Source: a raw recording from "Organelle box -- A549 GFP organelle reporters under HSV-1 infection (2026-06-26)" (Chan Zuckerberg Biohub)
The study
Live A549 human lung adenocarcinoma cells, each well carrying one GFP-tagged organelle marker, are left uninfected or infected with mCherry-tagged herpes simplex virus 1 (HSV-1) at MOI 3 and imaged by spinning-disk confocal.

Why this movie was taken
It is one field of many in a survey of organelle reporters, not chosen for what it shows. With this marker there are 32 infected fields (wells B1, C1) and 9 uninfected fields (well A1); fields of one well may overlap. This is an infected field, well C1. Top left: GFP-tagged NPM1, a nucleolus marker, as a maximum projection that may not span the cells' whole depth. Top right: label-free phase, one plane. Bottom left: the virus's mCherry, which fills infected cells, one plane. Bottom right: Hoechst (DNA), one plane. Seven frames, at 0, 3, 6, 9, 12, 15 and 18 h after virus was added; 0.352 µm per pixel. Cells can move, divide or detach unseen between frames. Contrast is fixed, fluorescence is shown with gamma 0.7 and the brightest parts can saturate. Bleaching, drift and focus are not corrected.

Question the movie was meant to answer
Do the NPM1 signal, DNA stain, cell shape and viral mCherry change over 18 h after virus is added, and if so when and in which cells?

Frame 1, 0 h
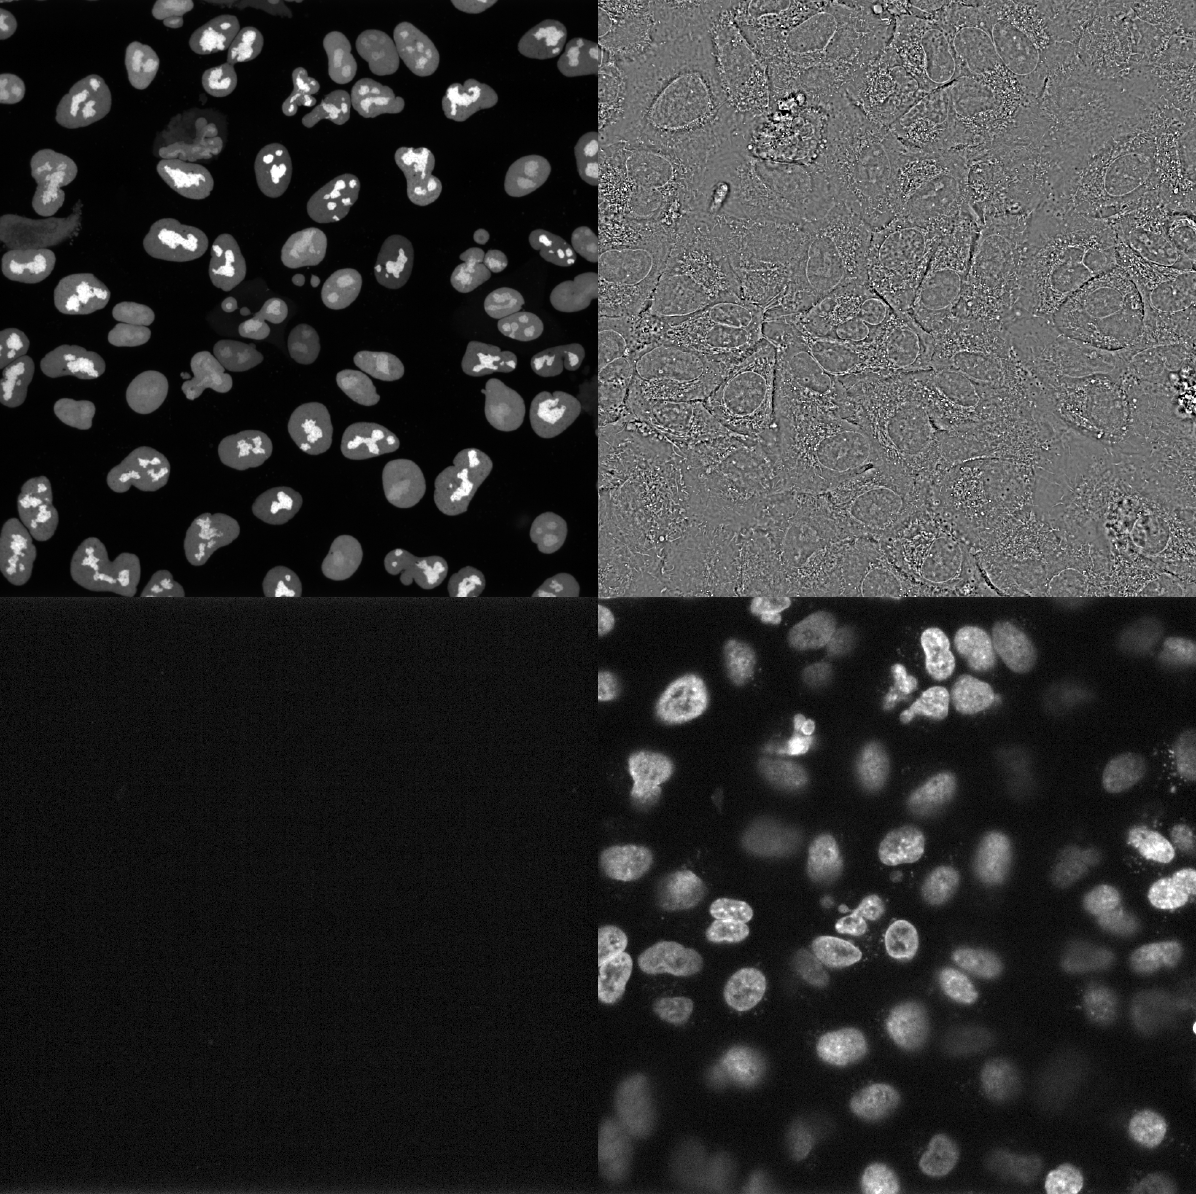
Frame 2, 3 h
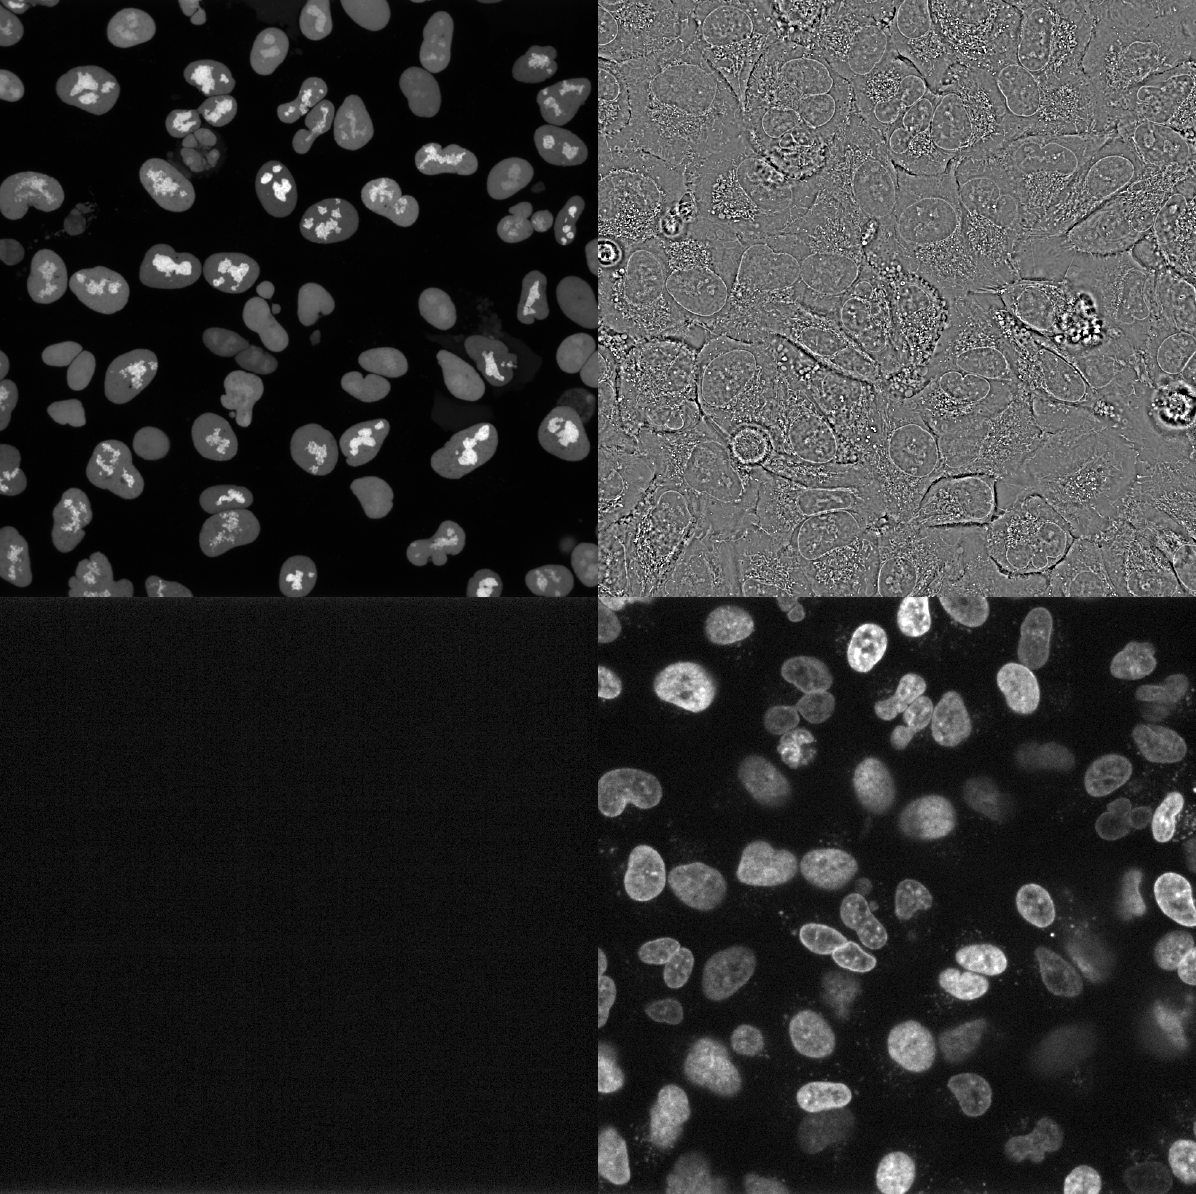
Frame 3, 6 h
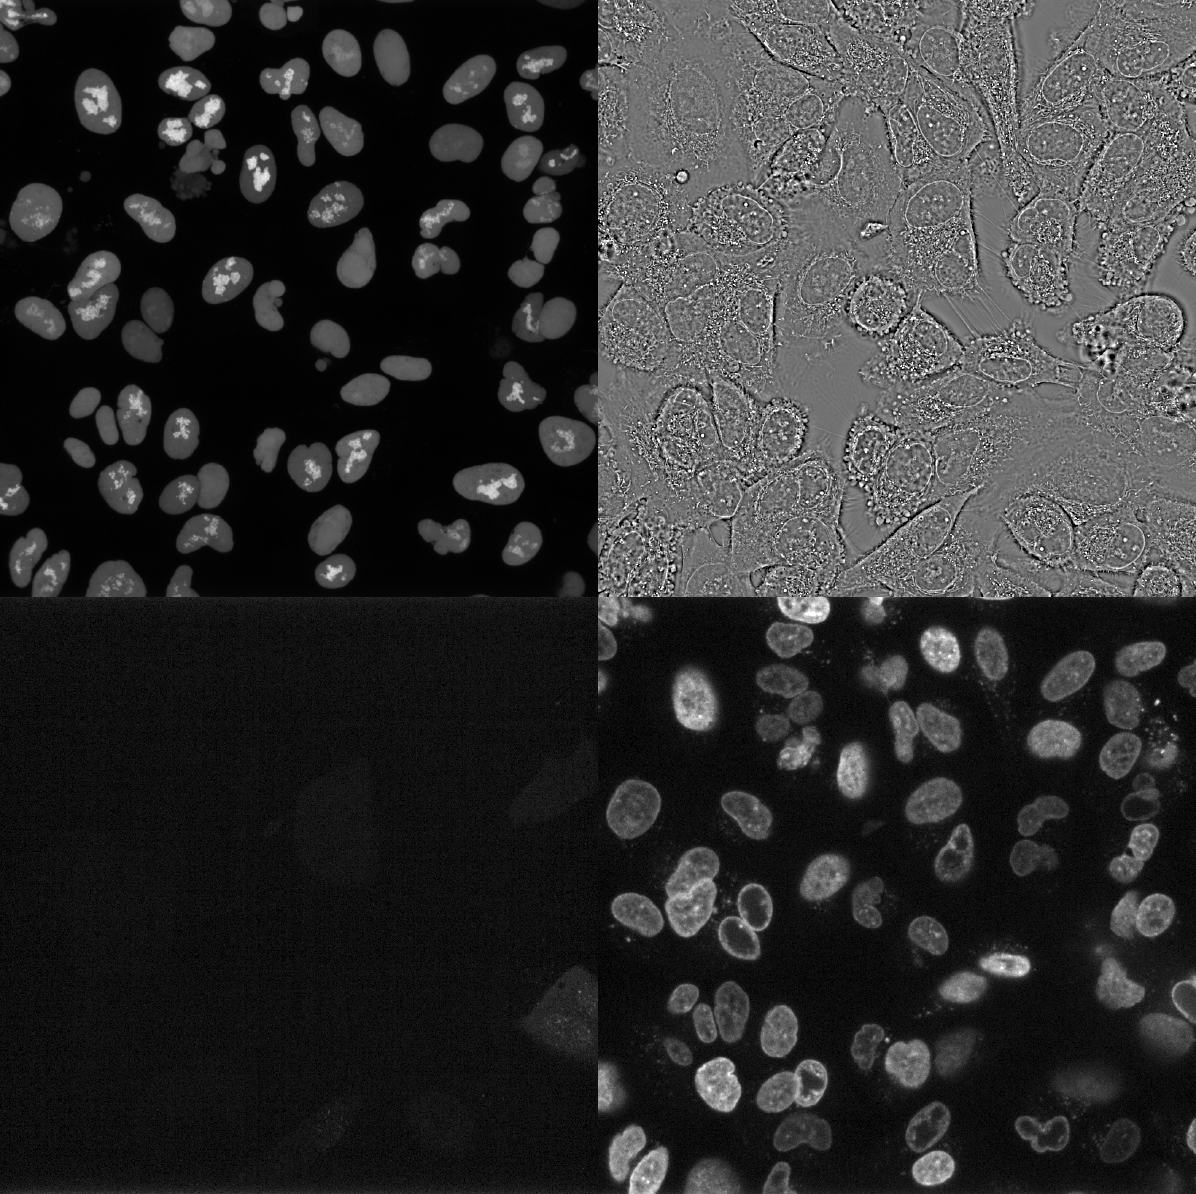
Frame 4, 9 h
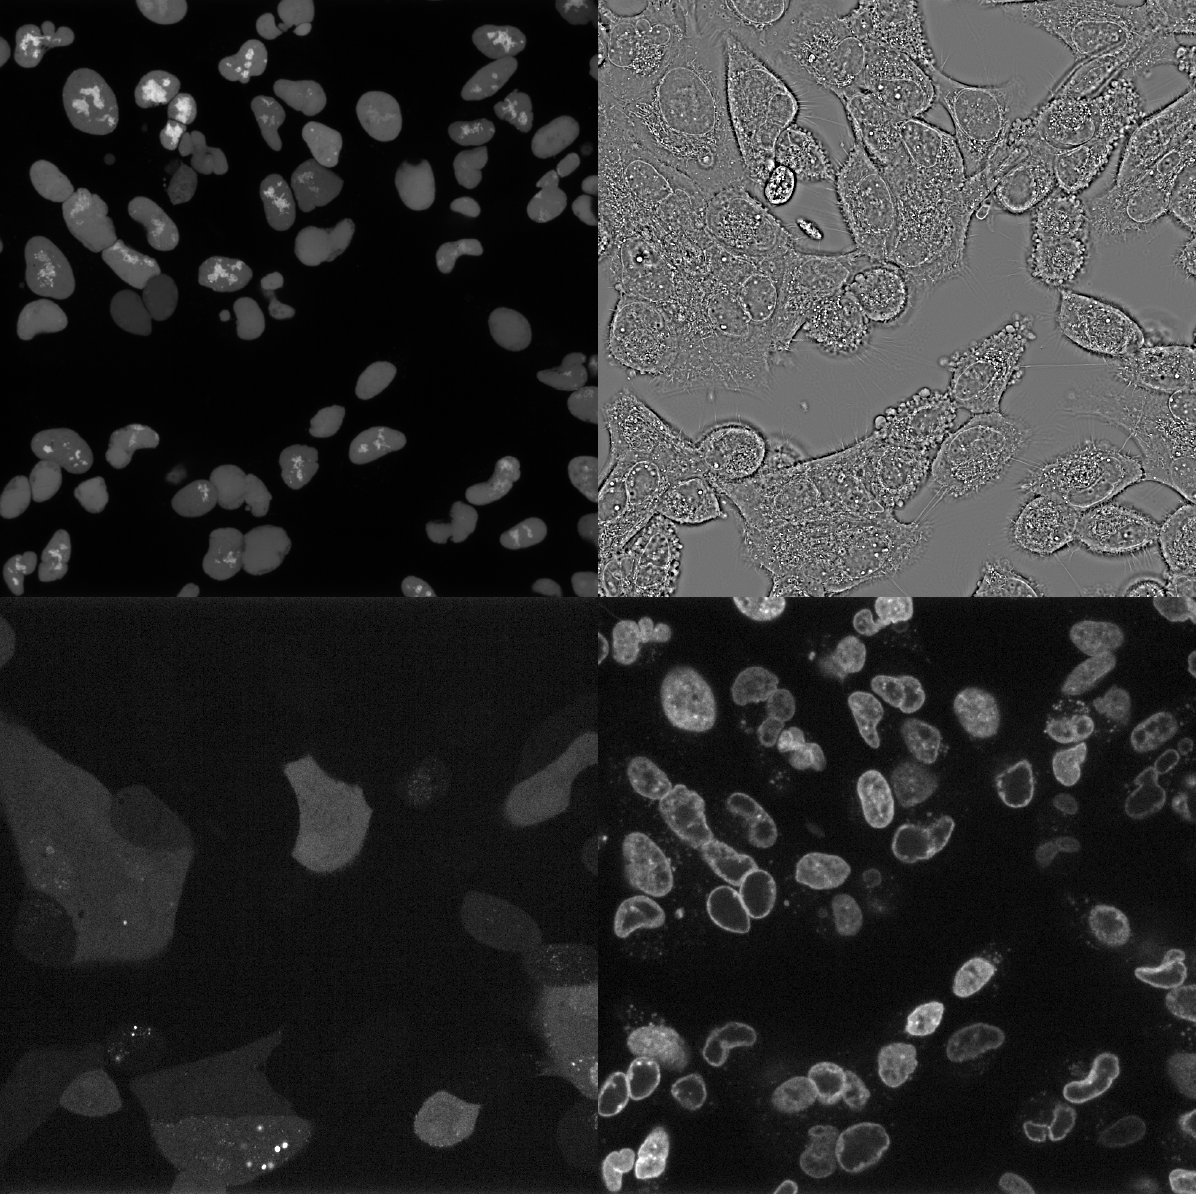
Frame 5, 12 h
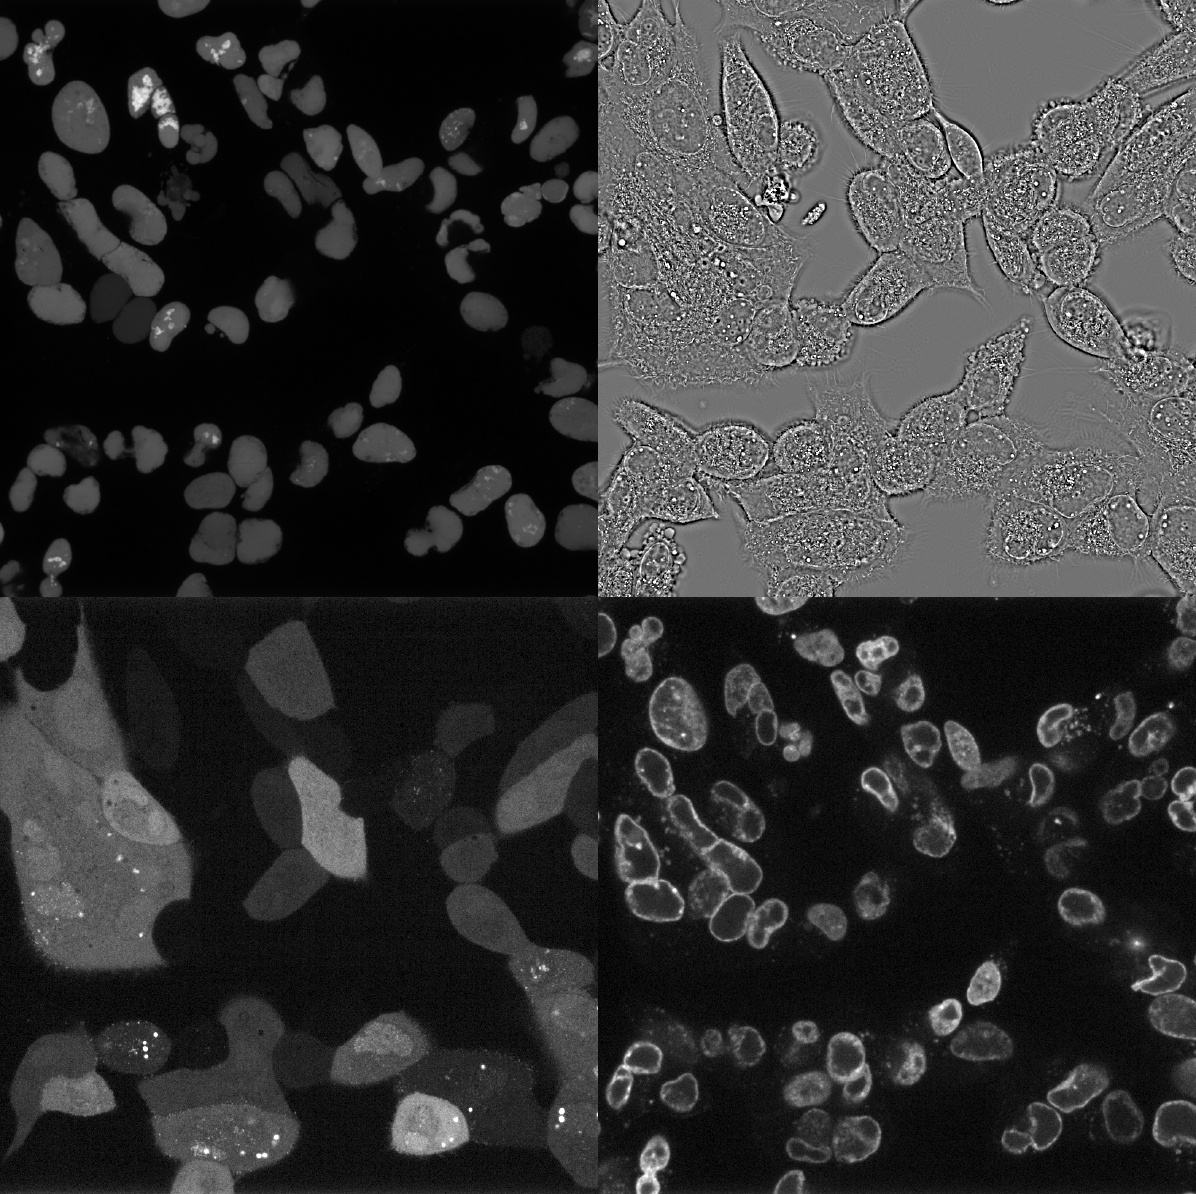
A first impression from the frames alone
Nucleolar NPM1 falls before any viral reporter is detectable. Frames: by 3 h the nucleolar share of NPM1 falls from about 24% to 15%, while mCherry stays at background in every cell. Nucleoli dim without a matching rise in nucleoplasm, so this is not simple release. Later single-cell losses, such as the large upper-left nucleus between 9 and 12 h, look like redistribution instead. Two uninfected fields lack the early fall. Inference: there may be two separate nucleolar responses, an early dimming and a later dispersal tied to chromatin hollowing. The early one could come from immediate-early viral proteins, tegument proteins, signalling on entry, or the inoculum itself.

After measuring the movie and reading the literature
Nucleoli fray before the herpes reporter lights up
Within three hours of adding herpes simplex virus, before any measured cell shows the virus's red reporter, about three quarters of the nuclei we could follow (39 of 53) lose over a quarter of their nucleolar NPM1 share, against 3 of 46 in uninfected fields, and many nucleoli turn ragged; why is untested.

No test here can name the cause: there is no mock inoculum, inactivated virus, immediate-early marker or full-depth stack. Two available tests of a cell-by-cell link were unhelpful. At 6 h, altered nuclei are no commoner in mCherry-positive cells (14/19) than in negative ones (80/119). Early loss was seen in 8/11 tracked nuclei that were mCherry-positive at 9 h, but also in 5/10 still negative.

What is seen is clear. NPM1 normally fills smooth, bright nucleoli. Between 0 and 3 h, 39 of 53 followed nuclei in three infected fields lost more than a quarter of their nucleolar NPM1 share, against 3 of 46 in three uninfected fields. Many nucleoli also became granular and lacy. None of 135 infected nuclei had mCherry above threshold at 3 h; 19 of 138 did at 6 h. Small falls are common without virus (15/48 exceed 0.03), so only larger ones are informative. Blurring, averaging, noise or lower gain applied to uninfected frames does not produce the change; edge sharpness is stable. A projection of limited depth cannot be fully excluded.

'Before the reporter' means before this reporter is detectable, not before viral genes act. It is not universal: one main-field cell keeps bright nucleoli to 18 h although weakly mCherry-positive from 12 h. 'No matching rise in nucleoplasm' is measured (x0.91-0.99), but drift and the projection leave release versus loss undecided.

Two separate responses are not required, nor excluded. Of 22 early fallers with signal left, 14 fell again by 6 h, 4 held and 4 rose. Nucleoplasm also fails to rise between 6 and 9 h, so this does not mark a distinct early step. The upper-left nucleus offered as the second kind was nearly unchanged to 6 h, then lost its nucleoli as mCherry rose: a late starter.

An inoculum or well effect remains a real rival: one uninfected well, and a slight difference already at 0 h. Patchiness and progression to near-total loss favour infection.

HSV-1 redistribution of B23/NPM1 is known. The nearest paper opened, in fixed HeLa cells, places marked change after 8-14 h. What is left as new is the partial loss and fraying by 3 h in living A549 cells. The timing resembles CDK9 inhibition and HSV-1's shutdown of host transcription, though alpha-amanitin alone had little effect. That link is inference.

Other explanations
1. Inoculum, medium or well effect without viral gene expression: about 20%, raised. For: one uninfected well, no mock inoculum described, slight difference at 0 h (28/136 vs 5/61), and no enrichment in mCherry-positive cells at 6 h. Against: cell-to-cell patchiness and progression to near-total loss (medians 0.000-0.001 by 15-18 h in two fields).
2. Two responses (first reader): about 30%. For: 8/22 early fallers held or rose 3->6 h; link with DNA hollowing absent at 3 h (rho 0.04-0.15), present at 9 h (-0.31 to -0.51). Against: 14/22 continued; same nucleoplasm behaviour early and late; the cited nucleus was a late starter. mCherry-negative nuclei falling steadily could fit either.
3. UL24 as early trigger: about 10%. It can disperse B23 but is described as a late protein.
4. Imaging artefact: about 4%. Blur, averaging, noise and gain do not reproduce it. Untested: limited depth of the projection and nucleoli turning in z; these would not obviously give lacy texture only in infected wells.
5. Change in cell mix or mislinked tracks: cannot be the sole cause (main-field links were eye-checked) but adds error. A1_0's untracked median fell 0.437->0.214 while tracked nuclei changed -0.019.
6. Degradation or export instead of release: open; a maximum projection is not a mass balance.

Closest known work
NEAREST, PMC2885023 (passages read): HSV-1 in fixed HeLa, MOI 5. B23.1/NPM1 still marks nucleoli at 7 h and is gone from discrete centres by 24 h; authors say it 'is not markedly affected until after 8-14 h', agreeing with Calle 2008 (not opened). Same protein and end state; differs in cell line, antibody vs live GFP, and later onset. LEFT AS NEW: partial early loss and fraying at 3 h, counted per nucleus. 'Not markedly affected' by eye need not contradict a partial fall.
PMC3019417 (opened whole): abstract; HSV-1 redistributes B23, nucleolin, fibrillarin, UBF; UL24 sufficient for B23. Same end state, no time course.
PMC10535440 (passages): UL24 called late; nucleolin dispersal at 18 h.
PMC10723795 (passages): CDK9 inhibitors disassemble the NPM1 layer; live NPM1-GFP filmed. A drug, not a virus. Alpha-amanitin had only a minor effect there, so Pol II arrest alone may not suffice, which counts against simple shutoff.
PMC8473234 (passages): HSV-1 shutoff by 3-4 h; no nucleolar morphology found.
PMC5722503 (passages): Pol I inhibition lowers early HSV-1 transcription.
PMC4169428 (search abstract only): ICP22 binds CDK9. PMC9412354 (abstract only): KSHV nucleolar disruption.

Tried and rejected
REJECTED AS CAUSES: focus (edge sharpness 0.50-0.53 throughout), density (B1_7 has 23-27 measured nuclei at 0-9 h, like uninfected fields), saturation (wrong direction), blur, averaging, noise and gain.
CAME OUT AGAINST OR EMPTY: enrichment of altered nuclei in mCherry-positive cells at 6 h (14/19 vs 80/119, p=0.79); early loss predicting mCherry at 9 h (8/11 vs 5/10); link of nucleolar loss to DNA hollowing at 3 h; share vs mCherry at 9 h not significant in B1_7 (rho -0.21) and at 6 h wrong-signed in the main field (rho 0.10, n.s.). 8 of 22 early fallers did not continue falling.
UNEXPLAINED: in B1_7 at 3 h share correlates with background-level mCherry (rho -0.50, p=0.008), not in the other two fields (-0.07, -0.05); either faint early reporter or chance.
CORRECTED from my first version: the main-field cell with the brightest nucleoli at 18 h (share 0.38) is weakly mCherry-positive from 12 h (0.009, threshold 0.0057), reaching 0.039. It is a counterexample to nucleolar loss always preceding the reporter, not an uninfected bystander. At 6-9 h 10/76 mCherry-positive nuclei are still within uninfected limits.

